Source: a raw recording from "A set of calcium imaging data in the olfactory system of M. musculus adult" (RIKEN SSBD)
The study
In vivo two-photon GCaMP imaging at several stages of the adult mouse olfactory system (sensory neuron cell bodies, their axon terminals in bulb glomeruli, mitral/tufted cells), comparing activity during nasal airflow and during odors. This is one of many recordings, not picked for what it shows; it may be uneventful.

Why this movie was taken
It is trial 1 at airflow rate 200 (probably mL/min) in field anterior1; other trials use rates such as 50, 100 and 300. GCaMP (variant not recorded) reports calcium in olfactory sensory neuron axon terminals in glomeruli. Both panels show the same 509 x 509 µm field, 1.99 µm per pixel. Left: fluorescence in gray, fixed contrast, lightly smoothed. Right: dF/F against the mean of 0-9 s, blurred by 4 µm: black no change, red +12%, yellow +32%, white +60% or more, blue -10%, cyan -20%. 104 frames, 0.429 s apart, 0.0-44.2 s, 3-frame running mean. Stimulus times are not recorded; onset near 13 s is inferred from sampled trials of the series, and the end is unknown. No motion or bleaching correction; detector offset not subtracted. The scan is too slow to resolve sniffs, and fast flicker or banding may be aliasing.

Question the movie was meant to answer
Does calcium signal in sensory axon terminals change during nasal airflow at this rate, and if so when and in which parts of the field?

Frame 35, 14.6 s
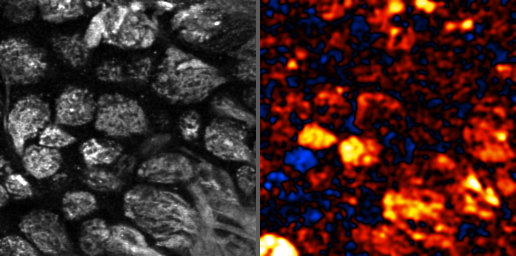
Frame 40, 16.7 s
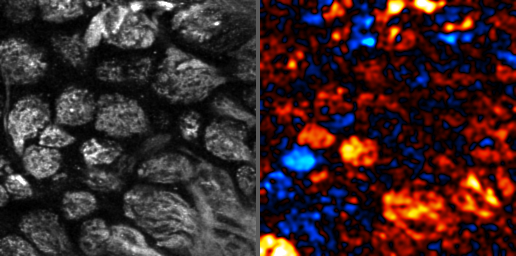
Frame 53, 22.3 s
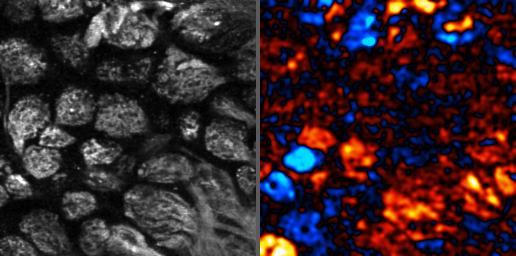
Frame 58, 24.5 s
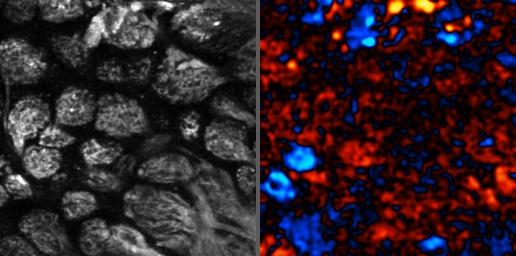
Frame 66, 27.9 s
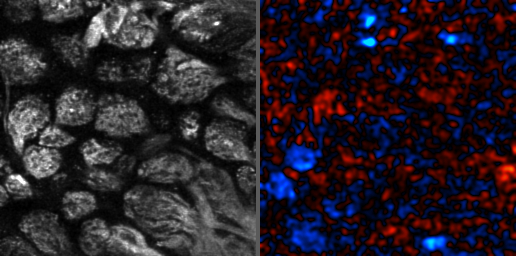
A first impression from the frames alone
A whole glomerulus loses calcium during airflow and recovers much more slowly than active glomeruli switch off. The frames show a uniform fall from 14.2 s, reaching -20% or below over the centre by about 20 s and staying there to about 24 s while the adjoining wedge is raised. After the probable offset near 23.5 s the active glomeruli collapse within about a second, but this one is still about -7% at 27.9 s and about 5% below its neighbours at the end. The notes report the same fall in every compared trial. A fall this large implies appreciable resting calcium in these axons (inference). The fall deepens as the wedge adapts, and at rate 50 it outlasts the neighbours' rises, which fits poorly with inhibition that follows local activity. Airflow reducing basal receptor-driven firing, or washing out a tonic ligand, would be an unusual response sign for flow-evoked input; slow GABA-B or D2 presynaptic inhibition remains possible.

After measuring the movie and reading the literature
Nasal airflow dims one smell-input glomerulus
In all six recordings checked, airflow through the mouse's nose dimmed one cluster of smell-nerve endings by about a sixth to two fifths while its neighbour brightened, and in four of them it clearly recovered seconds later than the brightened clusters I measured.

What is missing comes first: no calcium-insensitive label, z-stack, drug test, imaging of the nose or no-flow control is available, so the cause is untested.

What is seen is firm for one glomerulus. The round glomerulus beside the wedge dims during airflow in 6 of 6 movies. In the main movie it falls 23.6% at 20-23.5 s while the wedge is 24% up; corrected by weakly responding glomeruli the fall is 26.9%, against about ±1% before the stimulus. Of 264 discs of its size, only the two lying on it fall by more than 15% in all six movies, and none does before the stimulus. The independently computed right panel agrees.

Its recovery is clearly slower than that of three excited glomeruli in 4 of 6 movies; in the main one half-recovery comes at 26.6 s against 24.0-24.5 s. At rate 100 the comparison is mixed and at rate 50 it cannot be made.

Several measurements go against the first reading. The fall is weak at the rim. Two glomeruli below it fall by 12-14%, and some raised regions also outlast the offset. About half the late deficit here is field drift. The apparent grading with flow depends on correction: raw falls are 17% at both 50 and 100, 24-34% at 200 and 33% at 300.

Processing is an unlikely source. The running mean blurs by under half a second, no pixel of the glomerulus is clipped to black, and tissue moved less than a fifth of a pixel. An unknown black level could inflate percentages, and a single plane cannot exclude a depth change.

As to cause, a fall this large implies resting calcium (inference). At rate 50 excited pixels across the field are back to +4% at 20-23.5 s and +1.5% at 28 s while this glomerulus is still 16% down, so inhibition that tracks current activity fits poorly. Yet across rates the depth follows excitation, and falling glomeruli cluster, both as lateral inhibition would predict. I lean to an origin in the nose, about 55% given a real calcium change, with GABA-B or D2 inhibition a serious rival.

The record names no paper; the probable source, Iwata et al. 2017, could not be read and may plot this series. The nearest opened paper, PMC6768483, reports mild average suppression of dorsal sensory glomeruli with clean-air pressure changes; inhibition by odors is known (PMC7335155). What remains is one identified glomerulus, followed in time beside a rising one: a new case of a known kind.

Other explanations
(1) GABA-B or D2 presynaptic inhibition driven by other glomeruli, about 33%. FOR: seconds-long course; onset lags excitation by roughly 0.5-1.6 s at half level; depth follows field-wide excitation across rates; falling glomeruli are clustered. AGAINST: at rate 50 the fall outlasts the whole field's excitation by >5 s. A long-lasting inhibitor or activity outside the plane escapes this. Untested with drugs.

(2) Depth shift, about 6%. FOR: airflow could move the head; T's texture correlation drops to 0.958 (reference glomeruli 0.958-0.977) and to 0.907 in 300_1 (0.955-0.976); top-edge spots change strongly and reverse sign in 50_1, where the field is displaced 1.75 px. AGAINST: core-weighted loss; nearby weakly responding glomeruli do not fall with T. No z-stack.

(3) Blood-volume or pH effect, about 8%. FOR: seconds course; clustered in the lower left. AGAINST: stops at the wedge; dim tissue within a few pixels of T rises, though tissue 8-12 px away, which includes the ring glomerulus, falls. pH within T is not excluded.

(4) Bleaching or drift: accounts for about half the late raw deficit in the main movie, not for the reversible fall; <1%.

(5) Processing. The 3-frame running mean blurs timing by about ±0.4 s, too little for the lag or recovery. A subtracted black level would inflate percentages but not create a fall; no T pixel is at zero and <1% saturate. A single optical plane cannot exclude depth effects.

(6) Slow GCaMP decay: main bright neighbours drop by half within about 1 s of offset, T takes about 7 s to its minimum; unlikely as sole cause.

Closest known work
NEAREST OPENED: PMC6768483 (2019, passages read): OMP-GCaMP6f sensory axons, wide-field, clean air and vacuum; the dorsal bulb 'only shows mild response suppression' at intermediate pressure changes. Same: sensory input, clean air flow, reduced dorsal signal. Differs: z-scored average over 99 glomeruli. LEFT AS NEW: one identified glomerulus falling repeatedly below its own baseline beside a rising one, with time course.

PMC13116878 (2026, passages read): basal activity differs between glomeruli and falls after nasal TTX, sensory-neuron ablation or nostril plugging. Same: resting activity that can fall. Differs: mixed cell labelling, awake; blocking rather than adding airflow lowers it, which goes against a simple reading here.

PMC7335155 (2020, passages read): inhibitory odor responses in sensory axons. Same: sign and cell type. Differs: odors.

Inagaki et al. 2020 Cell Rep (not opened; title only): likely closest for odors.

PMC12506969 (passages read): airflow discrimination and inhibitory network; no sensory-axon suppression in the passages read.

Wu et al. 2017 (PMC6596515, could not be opened): airflow maps.

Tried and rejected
Drift correction: reduces the late deficit in the main movie (raw -10.2% to -5.7%) but not the fall. 
Lateral motion <0.2 px; saturation and black clipping in T: rejected. 
'An artefact of the reference chosen': rejected for sign and rough size, but the reference does affect the grading: corrected values suggest 50 < 100 < 200 < 300, raw values do not; dose-dependence is not claimed. 
'Picked by chance': 0 of 264 discs fall 5% in all six pre-stimulus windows. 
'Brightest glomeruli always fall': not supported. 
'Only T falls', 'uniform', and 'all raised glomeruli switch off within a second': rejected. 
The rate-50 exponential fit did not converge; 10% onset times at rates 50 and 100 were noise-triggered and are not used. 
Top-edge spots not used: sign reverses in 50_1. 
Corrected statement from my first draft: I wrote that left-group neighbours do not fall; two below T do.

